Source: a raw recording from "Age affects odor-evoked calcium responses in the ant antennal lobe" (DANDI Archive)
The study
The authors image the antennal lobe of living clonal raider ants (Ooceraea biroi) to ask whether odour coding differs between young, nurse-like workers (about two weeks old) and older, forager-like workers (about two months old). Ants receive five general odorants and two alarm pheromones at 3% or 48% in paraffin oil, or the oil alone.

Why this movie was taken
It is one of many such recordings, not chosen for what it shows. A 61-day-old worker was given 3% propionic acid, a general odorant, triggered from 2.4 to 7.4 s. GCaMP6s (ObirOrco-QF2, 15xQUAS-GCaMP6s) reports calcium in Orco-positive olfactory sensory axons in the glomeruli. Right antennal lobe; up is lateral, right anterior, though the picture may be rotated or mirrored. Top row: mean of 4 planes 25-70 µm deep; bottom: mean of 4 planes 85-130 µm deep; glomeruli outside them are missed. Left: fluorescence; right: dF/F against the first 3 volumes (dark grey no change, brighter a rise, black a fall). 40 volumes, 1.21 s apart, 0-47.18 s; 0.385 µm per pixel. Planes were aligned in x and y only: depth shifts can give flicker or mottling, and bleaching slow dimming.

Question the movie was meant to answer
Does fluorescence in the antennal lobe change around the odour period, and if so where, when and for how long?

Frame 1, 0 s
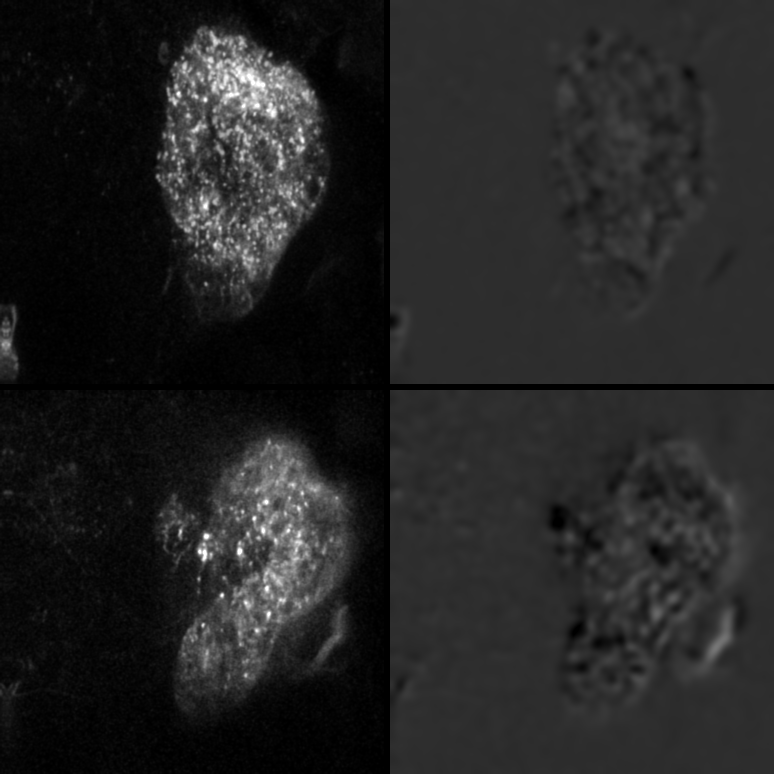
The Orco-positive olfactory sensory neurons are at rest, about two seconds before propionic acid is triggered. Their cell bodies lie in the antenna; what fills this lobe is their axon terminals, packed into glomeruli. In insects generally, neurons expressing the same receptor converge on one or a few glomeruli. Odour binding to a receptor-Orco channel depolarises the neuron, and spikes open calcium channels in its terminals, releasing transmitter onto projection neurons and local interneurons. GCaMP6s reports that presynaptic calcium, so activation should brighten a patch the size and shape of a glomerulus. A 3% acid may recruit few of these axons: in flies, small carboxylic acids drive ionotropic receptors such as Ir75a and Ir75b (PMC8575457), which do not need Orco. This reporter should miss ionotropic-receptor neurons unless they also make Orco, as some Ir8a-expressing neurons do in another ant, Harpegnathos (PMC11160473).

Resting GCaMP6s outlines a dense, speckled neuropil in the shallow planes, and a more diffuse elongated lobe with a small separate cluster beside it in the deep planes. The dF/F shows only fine mixed rises and falls, with no coherent glomerular rise. A strip beside the lobe is brighter than baseline in the deep planes but darker in the shallow ones, which suggests tissue displacement rather than neural activity. This volume also belongs to the baseline, so such differences set the noise against which a response must be judged.

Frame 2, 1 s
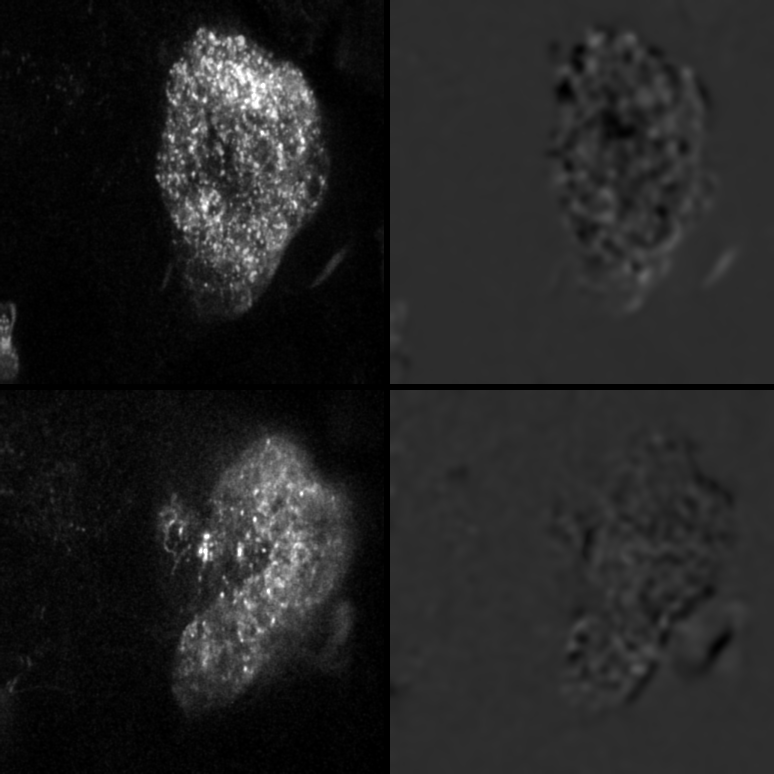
The sensory axon terminals are still at rest, before the odour is triggered, and what changed here is the brain's position rather than its activity. The strip beside the lobe has swapped depths: it dimmed in the deep planes and appeared in the shallow ones, the reverse of the previous volume. Calcium entry would not hand signal from one depth to the other, but a tissue shift along the optical axis would, so this supports the displacement reading. In a living ant, muscle contractions or haemolymph pulsation probably move the brain this way; the frames cannot say which.

The same shift explains why dF/F mottling grew in the shallow neuropil and faded in the deep lobe, with dark edges on the deep lobe's flank. Bright puncta, probably terminal varicosities or small axon bundles, drift in and out of the sampled planes, giving paired rises and falls. No glomerulus-sized patch brightens as a unit.

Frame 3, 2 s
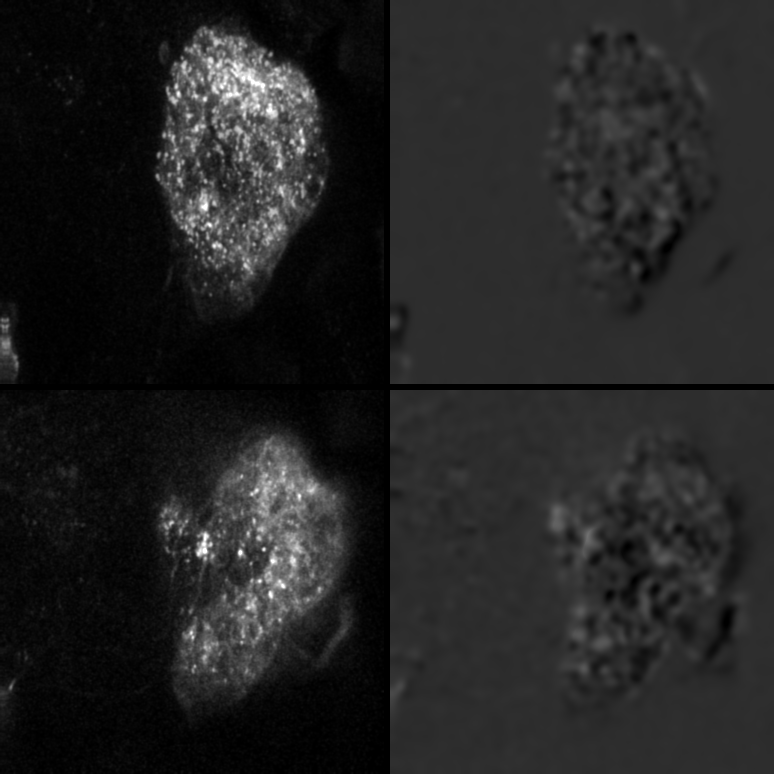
The sensory axon terminals show no recognisable odour response as the propionic acid trigger arrives. This volume falls almost on the trigger, and odour still has to reach the antenna, so little evoked calcium is expected yet. Because this volume is also part of the baseline, any very early rise would be partly subtracted.

The brain has moved again: the strip beside the lobe has left the shallow planes and looks sharper, with a changed outline, in the deep ones. The lower flank of the shallow neuropil now falls where it rose a volume ago, and mottling has returned to the deep lobe.

The strongest rise in the deep planes is in the bright puncta between the deep lobe and the small cluster, probably an axon bundle or dense varicosities; they average about 10% above baseline after starting about 8% below it. A change that reaches this size at the trigger is too early for odour, so it shows how far movement or spontaneous calcium can shift these puncta. The small cluster is also slightly brighter and has changed from a ring to a fuller clump. That favours different tissue entering the planes over calcium entry, though a weak rise cannot be excluded unless it fails to persist.

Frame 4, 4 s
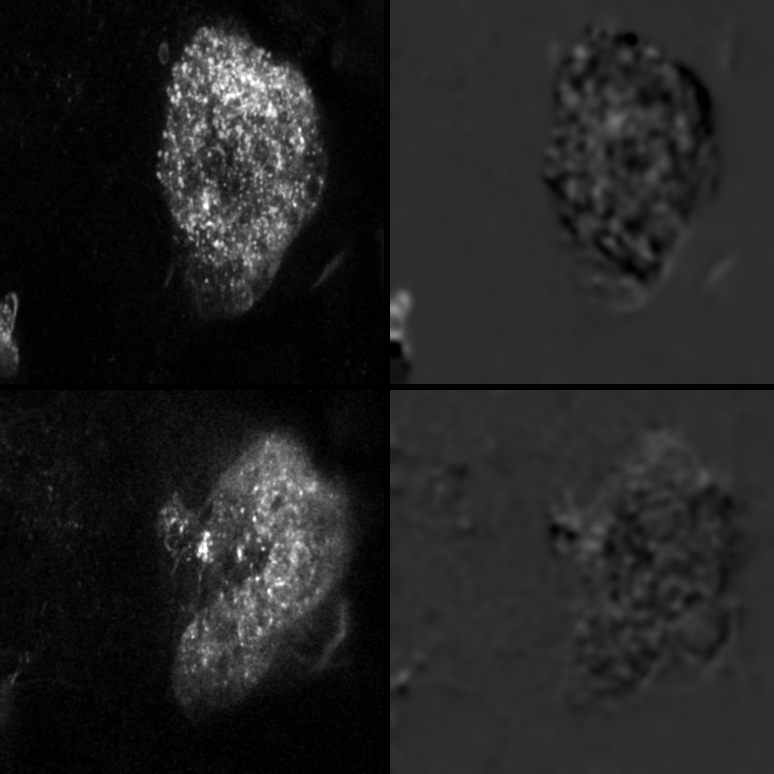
The Orco-positive axon terminals show no clear odour response about 1.2 s after the trigger, in the first volume outside the baseline. Odour transit from valve to antenna may use up part of that delay, and GCaMP6s itself takes a few hundred milliseconds to brighten, so a response could still be building.

Movement again explains most of the change. The shallow neuropil falls along both flanks while its lower tip gains a thin bright rim, the strip beside it returns to the shallow planes, and tissue at the far edge of the field shows a paired rise and fall. Calcium entry would not follow borders in this way.

The small deep cluster has gone back to a ring, with a rise beside a fall, so its earlier brightening did not persist as a unit and was probably displacement. One small patch in the upper-central shallow neuropil, faintly raised last volume, is slightly brighter now. It could be a weakly activated glomerulus, but it barely exceeds the surrounding mottling and needs to last.

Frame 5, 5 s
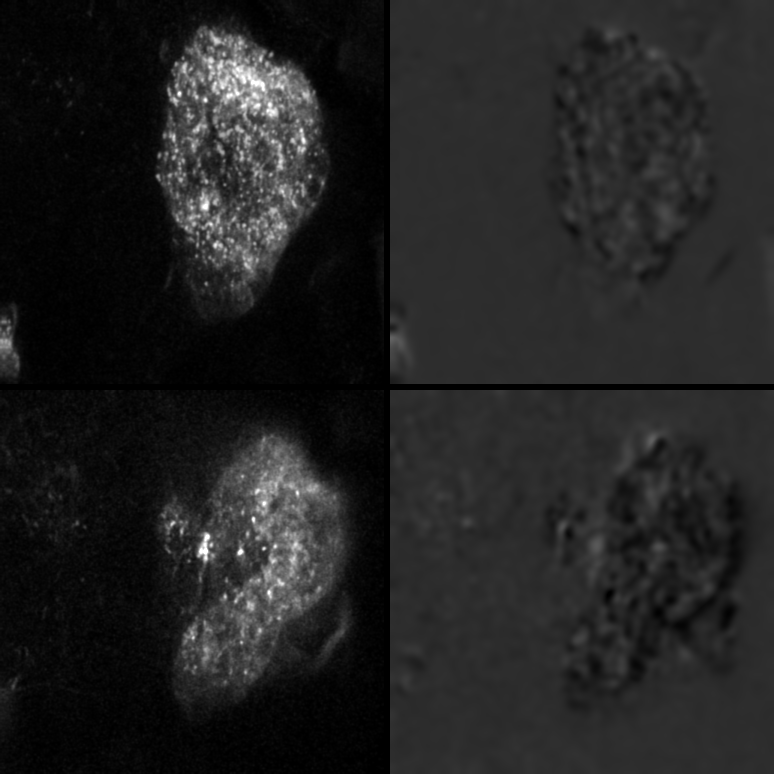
The Orco-positive axon terminals still show no clear response about 2.4 s after the trigger, with the odour still nominally on. This need not mean that the odour failed: in a young ant given 48% ethylpyrazine with the same trigger, glomeruli began to brighten only at 6-7 s, so delivery to the antenna may be slow. The faint upper-central patch in the shallow neuropil has sunk back into fine mottling, which weakens the idea that it was an activated glomerulus.

The deep lobe now has more falls than rises, darkest along its outer flank, with a paired rise and fall at its tip. Odour can suppress spontaneous firing in some insect olfactory neurons, but a fall hugging the border fits tissue slipping out of the planes better. The strip beside the lobe has again faded from the shallow planes, confirming continued depth movement.

Beside the deep lobe, the brightest puncta, perhaps an axon bundle or dense varicosities, remain about 10% above baseline for a third volume, the level they had already reached at the trigger. No odour-driven step has therefore been added, and small displacements of such bright structures could produce this, so they remain only a candidate.

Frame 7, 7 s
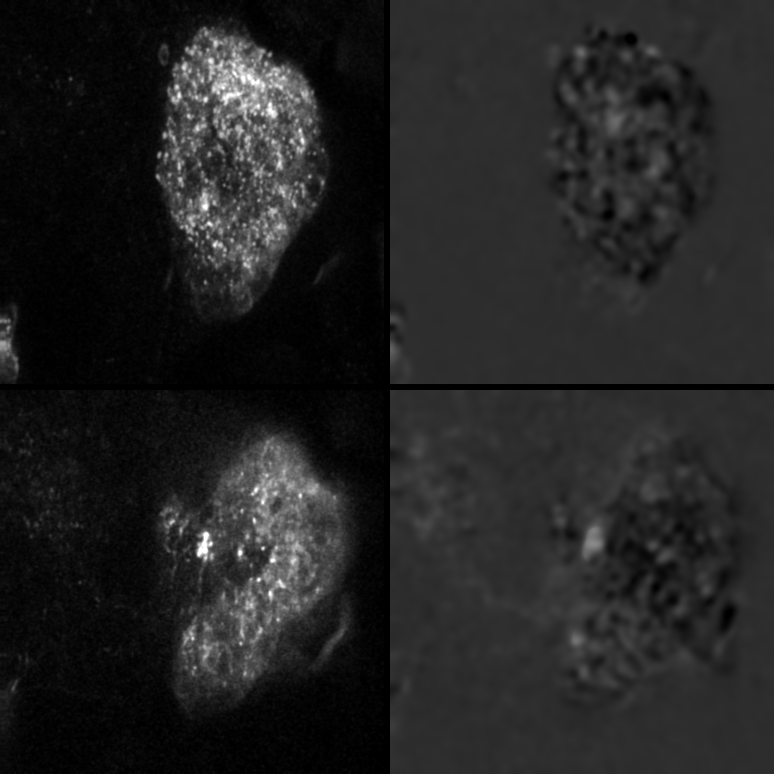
The sensory axons may now be giving a small, local response, strengthening the candidate noted at 5 s. The bright puncta between the deep lobe and the small cluster brightened over successive volumes, forming a compact patch roughly 10 µm across, without a matching fall beside it. Meanwhile the strip next to the lobe rose in the deep planes and then fell, so the patch did not simply follow that movement. Sustained odour-driven spiking, with calcium accumulating in the terminals of one small glomerulus or a tight axon bundle, would fit the steady climb. Slow drift of such bright structures into focus remains possible; persistence and decay after the odour ends will help decide.

The rest of the lobe shows no coherent recruitment. A spot on the lower near flank is raised for two volumes but was first paired with a fall, and the upper-central shallow patch has returned only amid stronger mottling, probably from depth movement.

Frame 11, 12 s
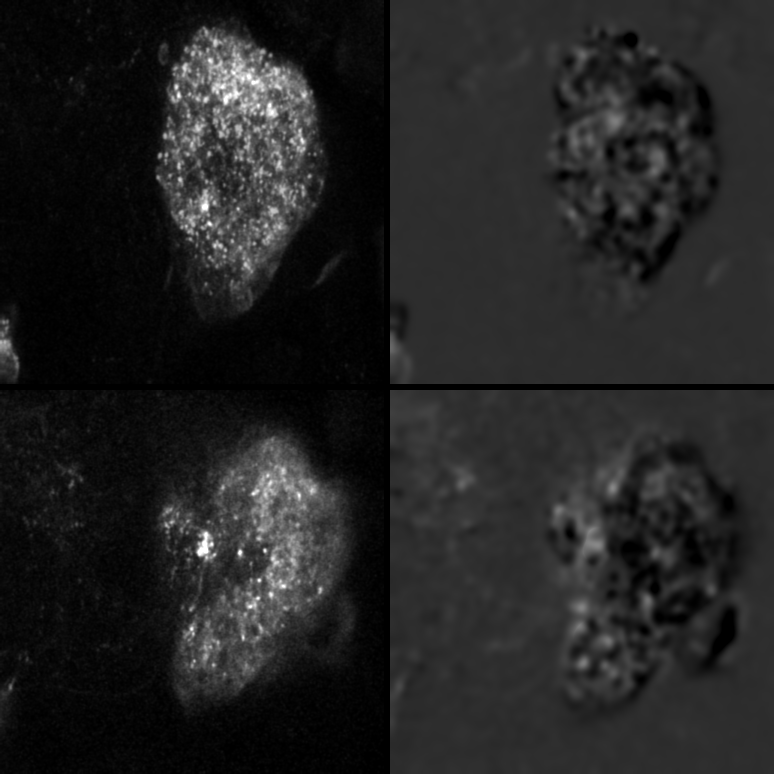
The candidate sensory axon patch beside the deep lobe stays active-looking after the odour: its brightness holds a plateau instead of fading. Averaged over the patch it remains near 30% above baseline from 8 to 12 s, although propionic acid was due to end at 7.4 s; by 12 s its outline is less compact but its total brightness is about the same. Outlasting the odour does not rule out a response, because in a young ant given 48% ethylpyrazine with the same trigger the glomeruli stayed bright for more than 10 s afterwards. Slow calcium clearance or lingering odour could do this.

The strip beside the lobe was raised in the deep planes at 8 s, fell at 10 s, returned at 11 s and dropped sharply by 12 s, while the patch barely changed, so that rapid movement does not explain the plateau. A slower shift remains possible: dim tissue well beyond the lobe has also brightened by about 15-25% in these volumes, with fine fibres and a distant spot coming into view. The rim of the small cluster and the lower lobe show mixed rises and falls. The shallow terminals show ring-like mottling, dark edges and a modest upper-central rise that comes together with a small oval profile beside the lobe, which suggests displaced tissue, not a coherent glomerular response.

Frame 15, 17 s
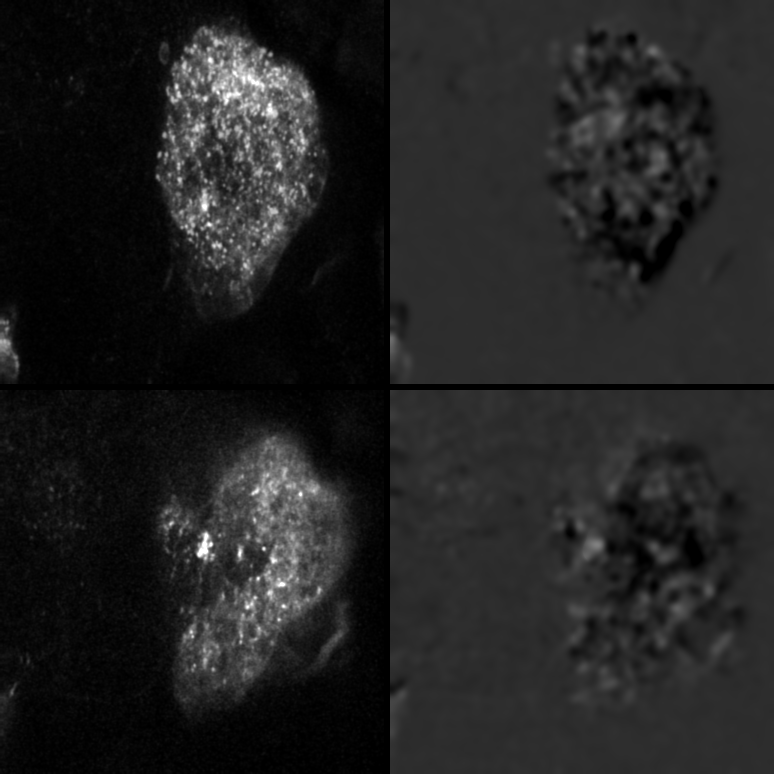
The candidate sensory axon patch beside the deep lobe has begun to dim, but has not switched off. It eased from about 27% above baseline at 13 s to about 21% at 16-17 s, almost 10 s after propionic acid was due to end. The strip beside the lobe swung from near baseline to a fall and then to a rise, so the patch does not simply track that movement. Slow calcium clearance or lingering odour would fit such a gradual decline. A small shift of these bright varicosities or axons fits as well: the dim tissue beyond the lobe lost its rise over the same seconds, the distant spot faded as its fibres left view, and a small dark spot in the neighbouring cluster has persisted alongside the patch.

In the deep lobe, a compact fall of about 25% has deepened slowly through the strip's swings, which suggests slow drift or bleaching of bright varicosities more than rapid movement.

In the shallow terminals, a faint broad rise in the upper half persists without a clear time course, probably also drift.

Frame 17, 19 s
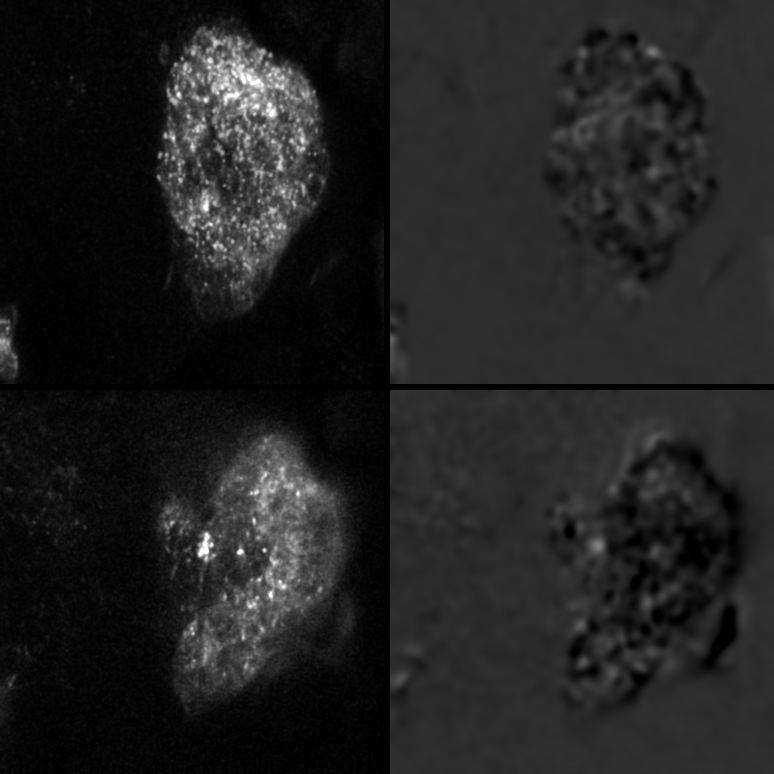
The candidate axon patch beside the deep lobe is still raised about 12 s after propionic acid was due to end, but its behaviour now looks more like moving tissue than calcium in one glomerulus. At 18 s it took the form of branching streaks toward the small cluster, and at 19 s it shrank back to a compact spot, with the dark spot beside it throughout, while its average brightness only edged down. Fibre-shaped streaks that come and go in about a second suggest axons slipping through the planes. Calcium in a few of these axons could also vary spontaneously, but nothing here is timed to the odour.

The brain did shift: the strip left the deep planes at 18 s and stayed out, while the fall along the shallow lower flank eased. By 19 s the deep lobe's top and outer flank are outlined by a dark rim, with a faint rise just outside the top. Such border-following falls fit displacement better than widespread silencing of terminals, and bleaching would be more gradual and even.

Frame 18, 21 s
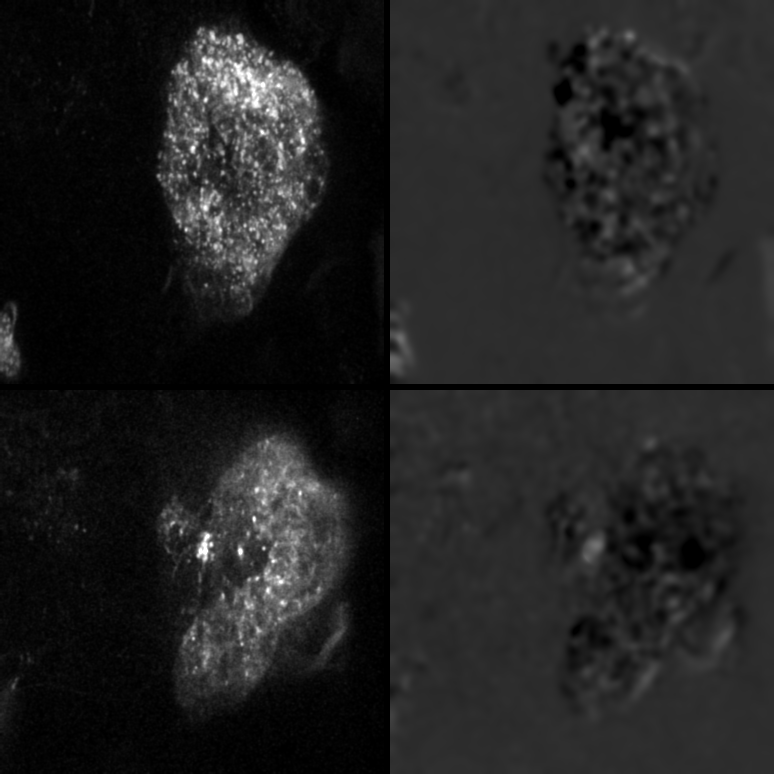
The Orco-positive axon terminals show no new odour-timed activity, and the brain has moved back in depth. The strip beside the lobe returned to the deep planes within one volume, and the dark rim around the deep lobe's outer flank largely cleared with it. Terminals silenced across many glomeruli would not recover along a border this way, so the rim was displacement.

The candidate axon patch stayed raised through that swing and is now slightly larger and elongated, while the dark spot in the neighbouring cluster has weakened. This makes a simple paired shift less convincing, but a rise 13 s after the odour was due to end still cannot be assigned to propionic acid. Lasting drift or spontaneous calcium in a few axons both remain possible.

As the rim clears, two compact falls stand out in the deep lobe. They are not new: they have deepened gradually since about 5 s, to about 20% and 30% below baseline. Reduced spontaneous firing is conceivable, but bright puncta slowly leaving the planes or bleaching is likelier. In the shallow terminals, falls switched from the outer to the near flank, again suggesting movement.

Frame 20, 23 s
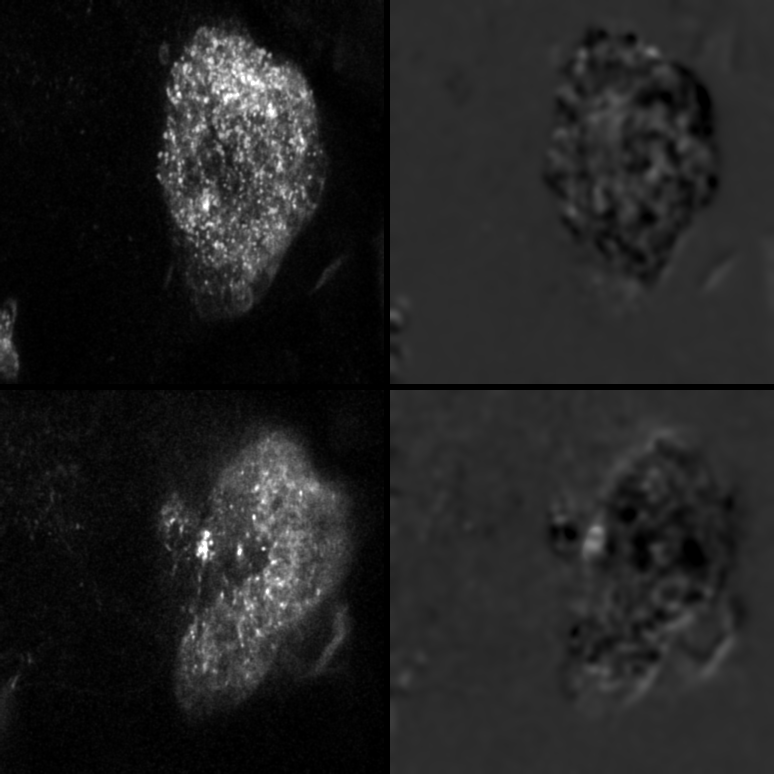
The Orco-positive axon terminals show no new odour-linked activity almost 16 s after propionic acid was due to end, while the brain keeps shifting. In the shallow neuropil, falls moved from the near flank to the outer flank, and a rise along the lower flank came and went within one volume. Tissue at the far edge of the field also brightened and returned towards baseline, so the disturbance reaches beyond the lobe.

The strip is now visible at both depths. My earlier picture of it simply swapping depths was too simple: it may extend obliquely, or move while the planes are scanned one after another.

The candidate axon patch remains raised and compact, but the dark spot in the neighbouring cluster has deepened again, restoring the case for a paired shift. The two compact deep-lobe falls persist and a smaller one has joined them. Lasting displacement of bright varicosities probably explains these, though altered spontaneous calcium is not excluded.

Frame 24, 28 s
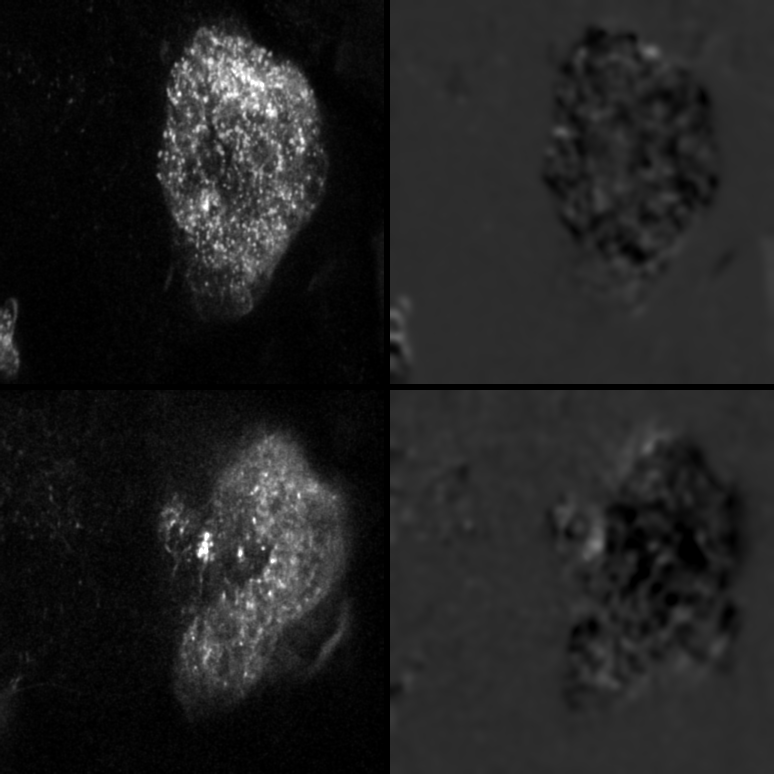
The Orco-positive axon terminals show no new odour-timed rise about 20 s after propionic acid was due to end; instead, the deep lobe has dimmed further. Its compact falls persisted and, by 27-28 s, were joined by a broader, patchy fall through the lobe's middle. This outlasted the strip's swing into the deep planes at 24-27 s and its return to near baseline at 28 s, so a slow depth drift, perhaps with some bleaching, fits better than the rapid movement alone. Lower resting calcium in these terminals is possible, but the patches do not resolve into glomeruli. In the shallow terminals, falls eased at 24 s and then returned, which bleaching alone would not produce.

The candidate axon patch stayed bright at 24 s while the neighbouring dark spot faded by about half, so my paired-shift argument at 23 s was too strong. The patch then nearly vanished at 27 s and was back at its 24 s level one volume later, alongside the cluster's own fall and rise. GCaMP6s in a set of axons would rarely lose and regain its signal together with unrelated neighbours like this, so displacement still contributes.

